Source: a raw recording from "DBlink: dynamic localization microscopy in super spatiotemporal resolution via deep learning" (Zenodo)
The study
The authors present DBlink, a neural network that takes a video of single-molecule localization data and outputs a reconstructed video. They test it on simulations, on experimental data under controlled motion and on live cells. The dynein data were shared by Stefan Niekamp and Ronald Vale.

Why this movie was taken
It is a cell-free single-molecule motility assay, shown as raw fluorescence, not as a network reconstruction; its exact role in the paper is not stated here. White/grey spots are dynein labelled with Halo-Alexa 488, probably purified yeast cytoplasmic dynein under TIRF (inferred); construct and ATP level are unknown. Red is fluorescently labelled static microtubules, apparently one still image repeated under every frame, so red cannot report microtubule changes. Polarity is unknown. Single panel, 199 frames, 2 s apart according to the paper, so about 0 to 396 s if every frame was kept; no clock. Scale is uncertain: 0.011 µm per pixel by the video's scale bar (cropped off), roughly 0.1 µm judging from spot width. No stimulus is reported. The video is compressed and shrunk 1.5-fold, with repeated playback frames removed. The other recordings in the set are unrelated and not controls.

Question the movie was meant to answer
How do the labelled dynein spots behave over time, on and off the microtubules?

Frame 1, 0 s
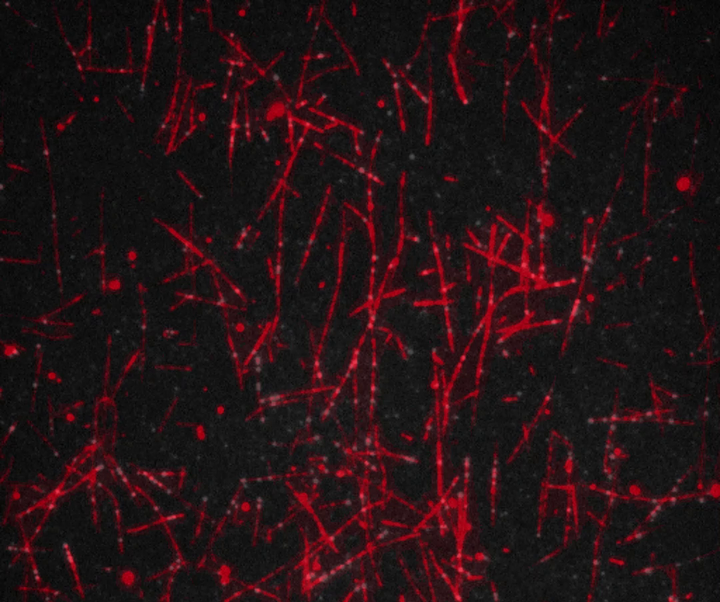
Dynein is a two-headed motor that uses ATP hydrolysis to step along microtubules, in cells mostly toward their minus ends. Each head is an AAA+ ring that grips tubulin through a small domain at the tip of a coiled-coil stalk. Because the heads release and rebind out of step, one usually holds on, so a single dimer of the yeast motor can walk for a micrometre or more at roughly 0.1 µm/s when ATP is plentiful, as other work has shown. Here the cell is stripped away: there is no dynactin-bound cargo or cytoplasm, only Halo-Alexa 488 dynein, probably the yeast protein, and microtubules fixed to glass. The assay asks where motors bind, whether they walk or stay put, and how long they last.

At the start dynein is already well loaded on the tracks. Discrete spots are strung along many filaments, some closely spaced, and a few seem to sit at filament ends, while fainter spots lie on the bare glass between them, probably motors stuck nonspecifically. This enrichment shows that dynein recognises the lattice, but one frame cannot separate walking motors from immobile ones. Brighter spots may be several motors within one diffraction limit. Filament polarity is unmarked, so direction must come from the motion itself.

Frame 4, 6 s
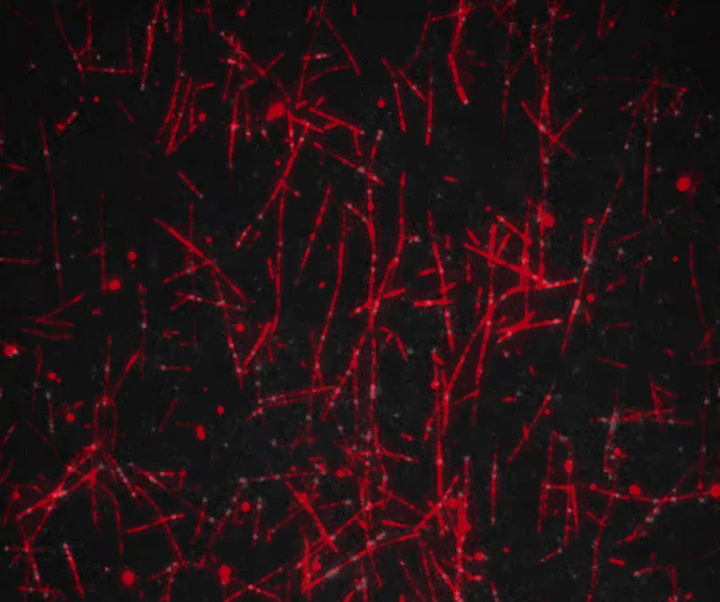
Dynein is mostly holding on to its tracks, and a few motors are already changing place along them. On the long filament running down from the central crossing, two separate spots draw together into a brighter, elongated patch within 4–6 s, because a motor moving up the track closes on one that barely moves. At roughly 0.1 µm/s, the unloaded yeast motor would cover only about 0.6 µm in this time, so most spots that stay about where they were, including several near filament ends, could be slow walkers as well as stationary motors. A few seconds are too short to read a consistent direction from any one filament.

The fading haze and faint spots on the glass coincide with a compression change, so they do not demonstrate detachment. The bright spots in a straight column left of the central bundle sit on a dimly labelled microtubule, not on bare glass, and at least one of them shifts along the column in these seconds, as a bound motor would if it were walking.

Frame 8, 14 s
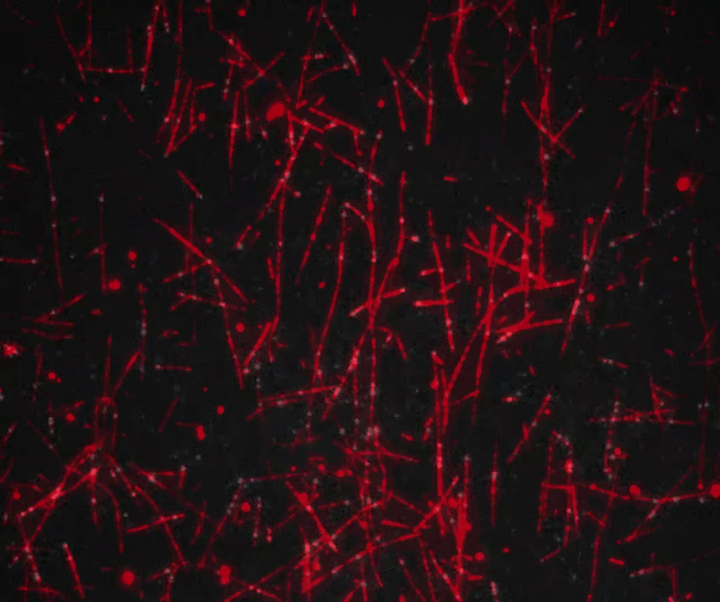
Dynein is walking, and on several tracks a motor can now be followed frame to frame. On the long filament below the central crossing, the patch seen at 6 s becomes more compact by 14 s as the climbing motor comes alongside the slower one. A second cluster farther down, present from 8 s, also shifts upward toward the crossing, so these are groups of motors on the move rather than fixed aggregates.

On the short oblique filament that passes through the crossing, a motor moves from mid-arm toward the filament's left end and is bright there by 10–14 s. On the slanted filament descending left from the crossing, another motor climbs toward a brighter, nearly still spot near its upper part. Purified dynein walks toward minus ends, so the ends being approached are probably minus ends, though nothing marks polarity directly. Many other spots hold position, consistent with slow, paused or inactive motors.

Off-track spots that strengthen at 10–12 s and are gone by 14 s follow the haze, so they are weak evidence for binding and release.

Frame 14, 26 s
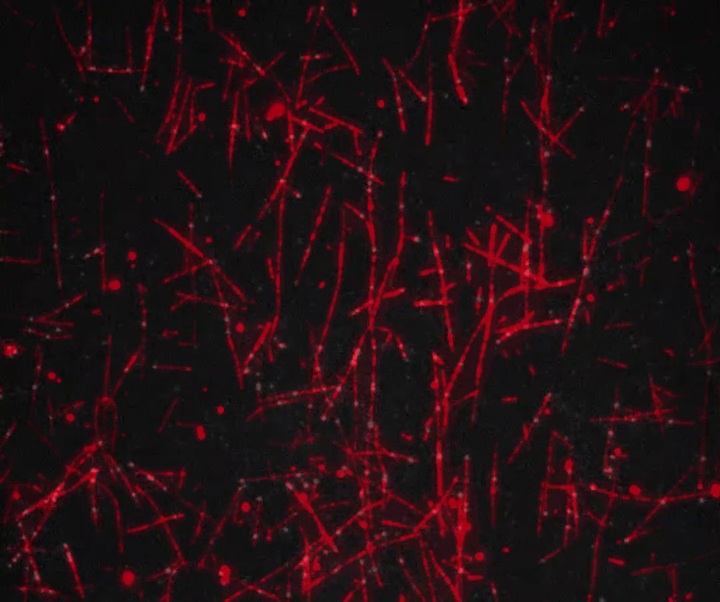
Dynein is walking along its tracks and turning over on them, while the total load looks broadly similar. The lower cluster on the long filament below the central crossing resolves into motors climbing toward the crossing at a similar pace, until the group thins by about 26 s. Ahead of them, the motor that caught up with a slow neighbour remains beside it. On the slanted filament descending left from the crossing, the motor that was climbing reaches the bright, nearly still site near the upper part and stays there, so that crowd grows by walking in rather than by fresh landing alone.

On the short curved filament by the crossing, motors move from the outer arm and the small side spur toward the crossing, away from the free end: one passes along the spur between about 12 and 22 s, and another is at the free end at 24 s and nearer the middle by 26 s. On the isolated filament at far left a motor also creeps upward. Motors are lost from the dotted line at the right and from an isolated short filament below the centre, where leaving, release or bleaching would each explain it. Many other spots stay put, so a slow or inactive fraction remains.

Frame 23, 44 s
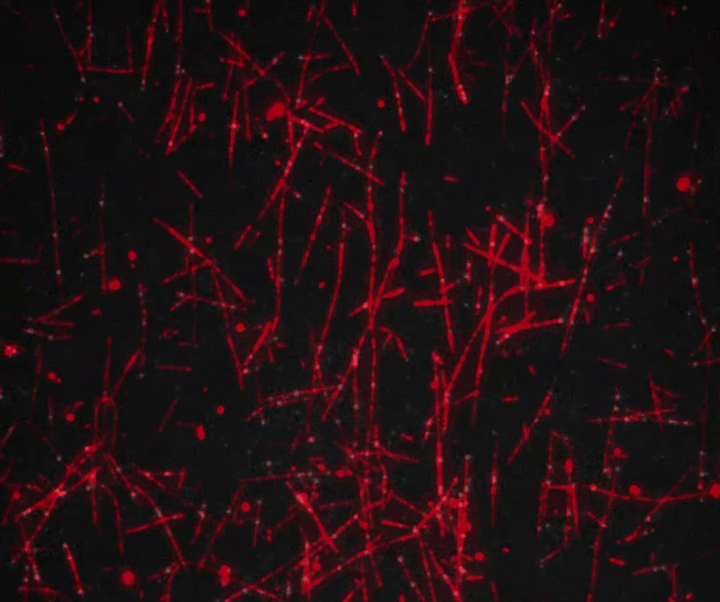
Dynein is walking to filament ends and leaving them within seconds. On the short horizontal filament below the long central one, one motor travels rightward from about 24 s, another follows the same way, and the right end stays bright to about 40 s before it empties. Motors therefore arrive there on foot and then let go or bleach. On the short curved filament by the crossing, a motor moves from the middle of the outer arm toward its inner end between about 22 and 38 s, so motors there leave the free end rather than gather at it.

On the long filament below the crossing, a closely spaced row of motors is clear at 32 s and sparser afterwards. One motor draws ahead of a much slower neighbour between 24 and 40 s and seems to overtake it, so the crowd forms and dissolves partly because motors on one track walk at different speeds. Dynein remains bright near the upper part of the neighbouring slanted filament at 44 s, a long-occupied site. On the isolated filament at far left, every motor that can be followed goes toward the same, upper end, as expected for one motor type reading one lattice polarity.

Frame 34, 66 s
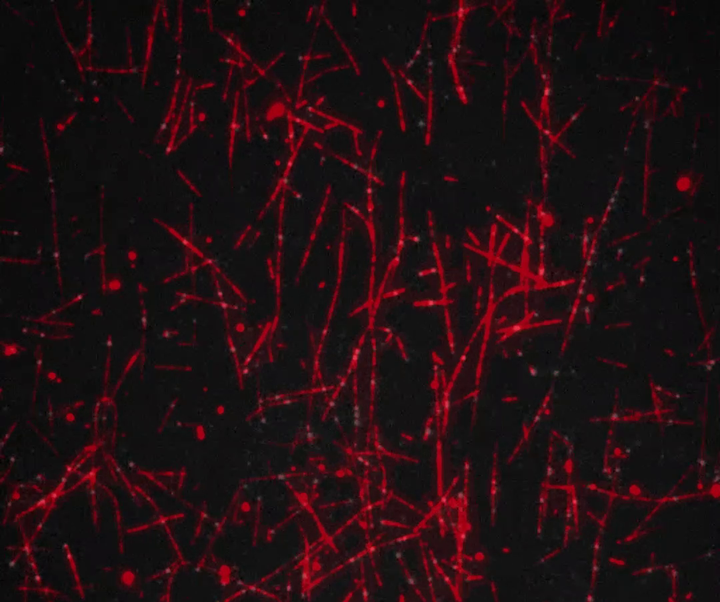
Dynein keeps loading and clearing different stretches of track, and walking accounts for much of it. At the upper end of the vertical filament at lower right, motors climb from lower down and reach the end by about 62 s, and the end is weak or empty at 66 s, so the stay there is the last part of a run. On the faint vertical track just left of the long central filament, motors land around 62 s as a blurred patch and separate into closely spaced spots at 66 s. Motors here move down, while those on the long central filament beside it move up, so the two neighbouring microtubules probably lie antiparallel.

Dynein near the upper part of the neighbouring slanted filament remains throughout, supporting stable or repeatedly refilled binding. On the very short horizontal filament right of the central bundle, a motor stands out at one end at 52–56 s and is gone by 58 s, a visit too short to say whether it walked.

Of two bright spots new at 66 s, right of centre, the brighter sits on a very short labelled microtubule fragment, so it is a landing on a track; the fainter one on the glass beside it is untested.

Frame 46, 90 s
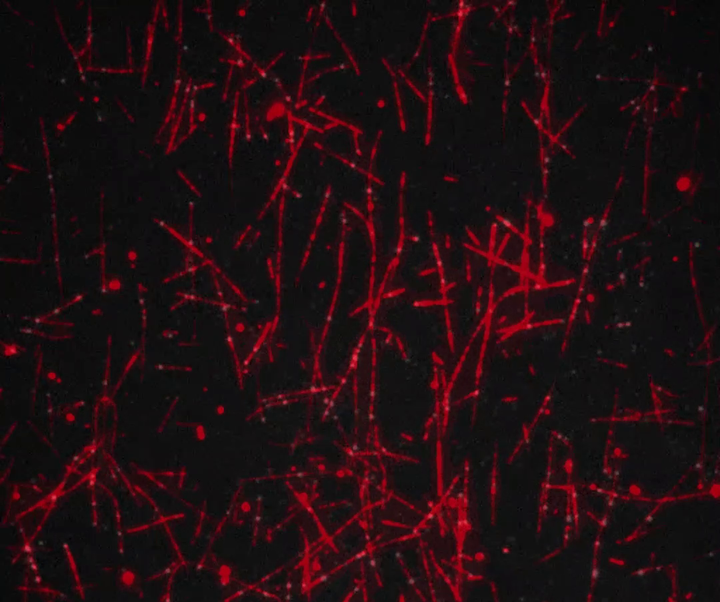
Dynein lands, walks off and is replaced. On the faint vertical track beside the long central filament, the motors that landed around 62 s walk down it at different speeds, and a faster one follows from about 78 s; as they pass toward the lower end by about 90 s, the row thins. The loss from that stretch is therefore walking, not only release or bleaching. On the long central filament, brief spots just below the crossing at about 78 s move up toward it and are sparser by 82–90 s. Walkers also climb the upper part of the slanted filament toward the crossing, while other spots lower on it hardly shift.

On the short horizontal filament right of the crossing, a motor is mid-length at 64–66 s, at the left end by 68–70 s and then gone; another is near that end at 88 s and on it at 90 s. Successive motors running to the same end fit better than one dye blinking in place.

The bright spot from 66 s moves along its short microtubule fragment to the upper end by 70–74 s and is gone by 76 s, so it was a brief walk and release or bleaching, not sticking to glass. Fresh spots at the right by 90 s likewise sit on or beside short labelled fragments.

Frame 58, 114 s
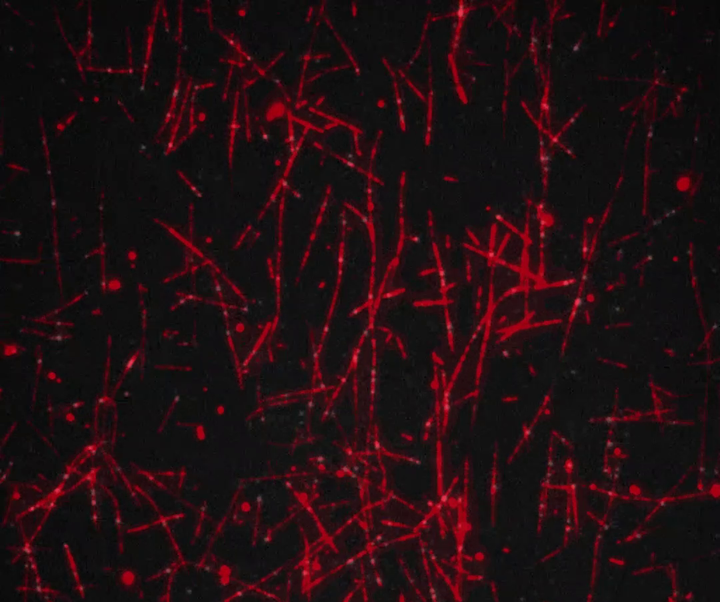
Dynein walks at very different speeds on different tracks, and even within one track. The motor on the isolated vertical filament right of the central bundle looks still from 98 to 114 s, but its position has drifted steadily down the filament since the first frame by about three spot widths. It is therefore a bound motor creeping forward, many times slower than the walkers on other filaments, rather than a rigidly stuck one. By contrast, motors on the long slanted filament above it, left of the antiparallel bundle, move several spot widths in a dozen seconds.

On the dim diagonal filament at upper right, motors are hardly visible at 90 s, but a sparse row appears by about 106 s and remains at 114 s. Fresh landings are the simplest explanation, since no earlier motors on that stretch could have walked in to make the row. Motors also accumulate on the upper arm of the branched bundle at left by 110 s.

On the central filament below the crossing, a closely spaced row at 106–114 s includes a motor climbing quickly past nearly still ones, showing how a row becomes crowded. The paired spots beside short fragments at right are gone by 114 s, which argues against permanent sticking, although bleaching remains possible.

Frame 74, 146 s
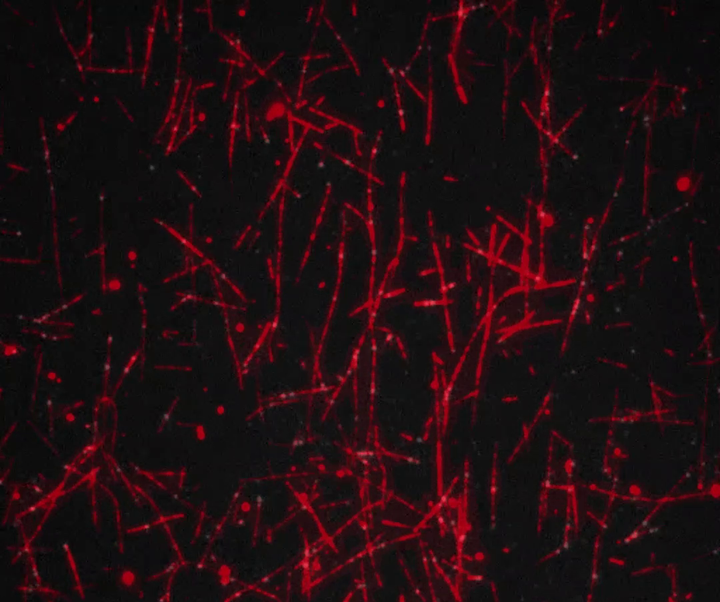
Dynein keeps walking along the tracks, with long slow stays and short fast runs on the same filaments. On the upper of the paired horizontal filaments left of the central bundle, one motor runs leftward from about 115 s, and another is on the same course from 130 s. On the long central filament a motor climbs to the crossing between about 120 and 138 s. Runs on any one of these tracks share a direction, so the microtubule's polarity, not chance landing, sets where motors go.

On the dim diagonal at upper right, one motor creeps toward the upper right from 112 s while others around it stay nearly still. The motor on the isolated vertical filament is still bound at 146 s and continues its slow downward creep, without a break since the start. The short horizontal filament right of the crossing reloads by about 134 s and then holds a motor near its middle, and dynein gathers on the horizontal track below the long central filament by 146 s, where motors both arrive and slow down.

The faint vertical row at lower right thins, so loss accompanies gain. For motors that vanish mid-track, release and bleaching still cannot be separated.

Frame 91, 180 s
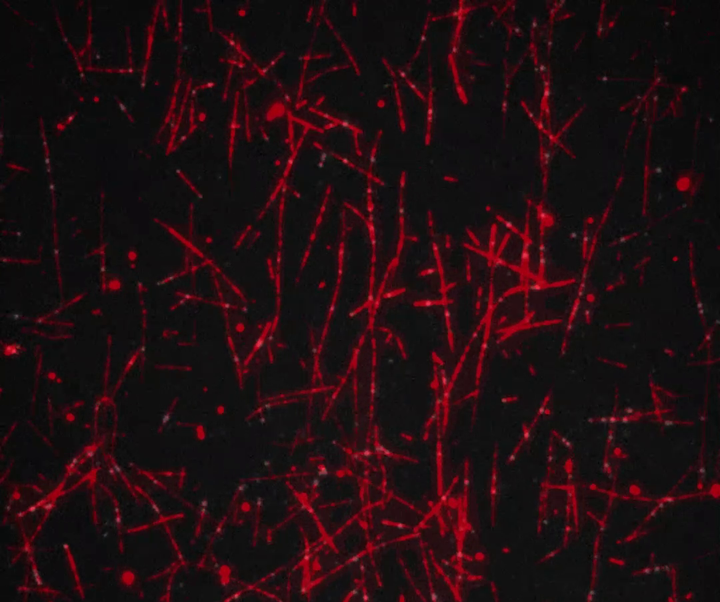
Dynein keeps exchanging on most tracks, while one slow motor outlasts its neighbours. The motor on the isolated vertical filament has now been bound for about 180 s and has crept roughly five spot widths down it, when a motor at full speed would have covered that distance in under half a minute. Continuous slow drift in one direction argues against serial replacement and against a rigor-like block; a motor stepping rarely fits better. If it is one dye, bleaching can be slow here, which tilts briefer losses toward release or walking off.

On the short filament right of the long slanted one's lower end, motors appear around 152–158 s, one stays near the right end to about 172 s, and it is bare by 180 s. The row on the dim diagonal at upper right has thinned, but the motor creeping along it since 112 s is still advancing toward the upper right. On the short oblique filament through the crossing, a motor walks to the left end between 160 and 192 s. On the angled filament at lower right motors gather from 164 s, and on the horizontal track nearby several are present by 180 s, at least two of them moving left. Landing from solution probably starts this group and walking then spreads it.

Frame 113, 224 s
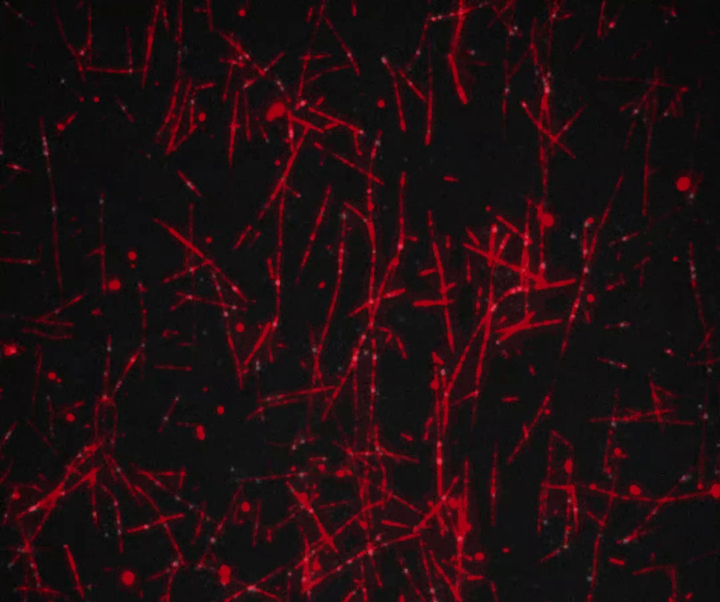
Dynein keeps exchanging: motors thin out on tracks that filled just before 180 s while others load elsewhere, with no clear loss of overall occupancy across this interval. The row on the horizontal track at lower right has become sparse by 224 s; the motors that can be followed there move left, so most of that group was walking rather than locked to the lattice. The cluster where the long central filament meets a short horizontal one below it stays prominent to about 194 s, then weakens. By 224 s a bright motor sits just below the central crossing, and another marks the upper end of the short filament beside the lower part of the long slanted one. Continued landing from solution would best explain why release and bleaching have not depleted the tracks.

On the short oblique filament through the crossing, dynein marks the left end at 208–210 s and the opposite end at 216 s, with neither bright at 224 s. These are different motors: runs on this filament go toward the left end, and no motor here covers its whole length in 6 s. On the isolated vertical filament the slow motor is still bound and still creeping downward.

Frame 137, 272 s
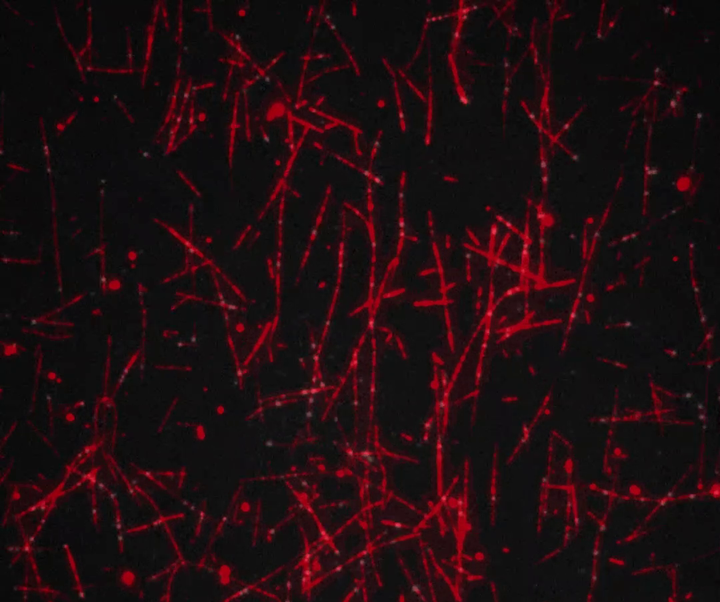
Dynein lands on, walks along and leaves the tracks, and one line of binding is now clear. Just below the lower end of the slanted filament left of the long central one, motors form a loose vertical column, conspicuous around 256–264 s and still partly there at 272 s. The tubulin label here is dim but continuous with the filament above, so the column is a faintly labelled stretch of microtubule. A motor that joins it by about 232 s climbs steadily through the interval, while another behind it climbs far more slowly.

On the faint track just left of the central filament, a motor moves down from about 236 s, while on the central filament motors climb to the crossing, one arriving near 270 s. Opposite travel on adjacent tracks again fits antiparallel microtubules, each setting one direction for its motors.

Elsewhere, stays are short. Motors form a row on the horizontal track lower left of the central bundle at 232 s that is much reduced by 240 s. By 272 s dynein again crowds the short horizontal filament below the long central one, which had thinned after 194 s, and sparsely reoccupies the dim diagonal at upper right. Resupply from solution probably offsets release and bleaching.

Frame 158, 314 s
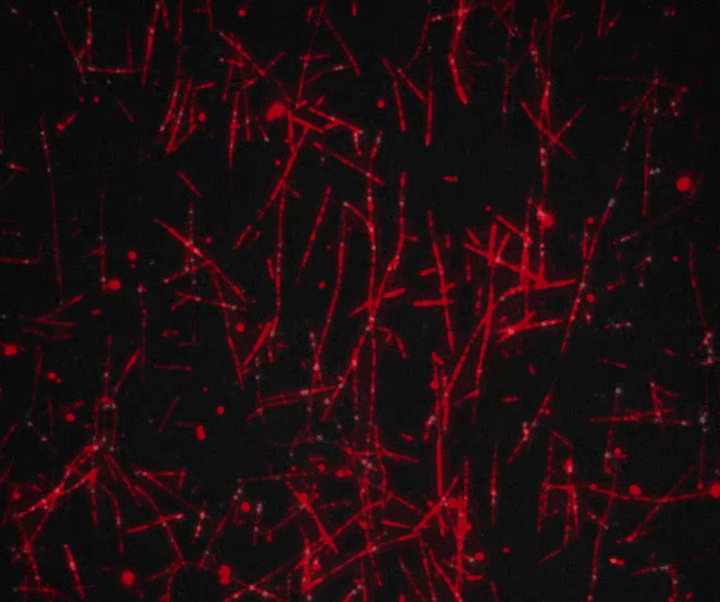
Dynein walks out of groups as well as into them. On the isolated slanted filament right of centre, motors gather into a bright cluster near mid-length by 300 s where a short second filament crosses it. A more divided group persists to 314 s because motors leave the junction in different directions, one up the long filament and others down the short one. The crossing offers binding sites on two microtubules, so some of the brightness is overlap, but the spreading itself is walking.

In the column below the slanted filament left of the long central one, motors are still numerous at 280 s, then thin out by 292–300 s, and only a few remain at 314 s. The motor that had climbed it steadily reaches the paired horizontal filaments above by about 296 s, so part of the thinning is motors walking up and out. One motor on the upper paired filament, creeping left since about 242 s, continues there. Around the central crossing, motors brighten at 286–300 s, then weaken, another short-lived crowd.

The slow motor on the isolated vertical filament is still traceable at about 312 s, after more than five minutes and some seven spot widths of creep. Overall loading is level after a modest early fall, consistent with supply from solution matching loss.

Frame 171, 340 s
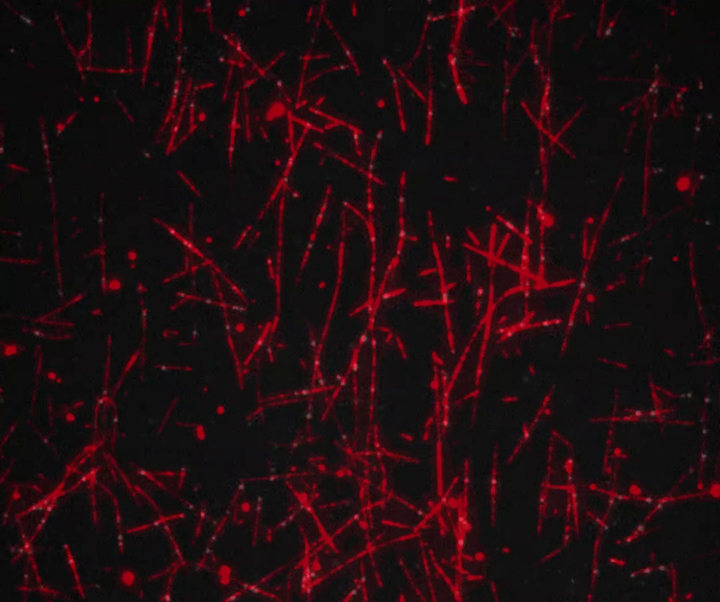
Dynein walks up the slanted filament that descends left from the central crossing, and loading there outpaces loss. Few motors stand out at 314 s, but several mark it by 328–332 s and a row remains at 340 s. The bright spot near the crossing at 340 s appears lower down at about 328 s and climbs toward the crossing, so the row is built by landing on the filament followed by walking up, not by motors walking in from the crossing. Farther down, another motor creeps the same way much more slowly, and a third site near the upper part hardly moves.

Other groups disperse. The cluster on the short horizontal filament below the long central one fades within several seconds of 314 s. The group at mid-length of the isolated slanted filament right of centre is smaller by 340 s, as motors continue to spread from it. On the upper of the paired horizontal filaments left of the central bundle, dynein marks nearly the same place from 314 to 332 s: a motor that had walked in from the right now barely advances, while another starts leftward from near it at about 328 s. A slow or paused motor in the lane evidently does not block the track.

Overall loading remains substantial, so resupply probably still offsets release and bleaching.

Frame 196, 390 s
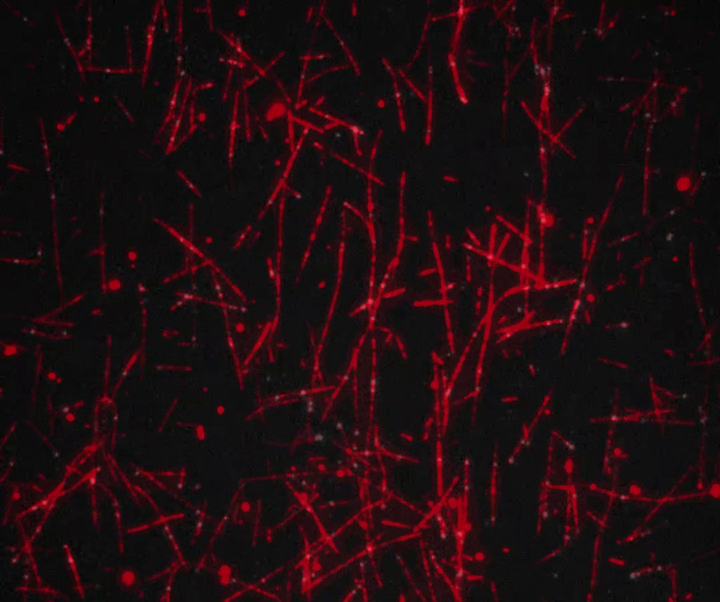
Dynein is still walking and turning over near the end of the recording. On the slanted filament descending left from the central crossing, the bright climbing motor reaches the crossing by about 352 s, and the row thins by 356–364 s and is not restored by 390 s, leaving mainly a slow climber. The horizontal track at lower right holds a row to about 356 s, with motors moving left along it, and is sparse at 390 s. On the upper paired horizontal filament left of the central bundle, successive motors run left away from one that hardly moves. Motors gather on the vertical bundle at upper right by 390 s, and the dimly labelled column below the slanted filament also refills.

On the isolated slanted filament right of centre, dynein marks the junction near mid-length in several frames up to 382 s, and it is still there at 390 s when a bright spot appears at the lower end. Motors on the long filament walk toward its upper end, so the lower spot is a separate landing, not the middle motor moving down.

After six and a half minutes the tracks remain occupied, consistent with continued resupply from solution.

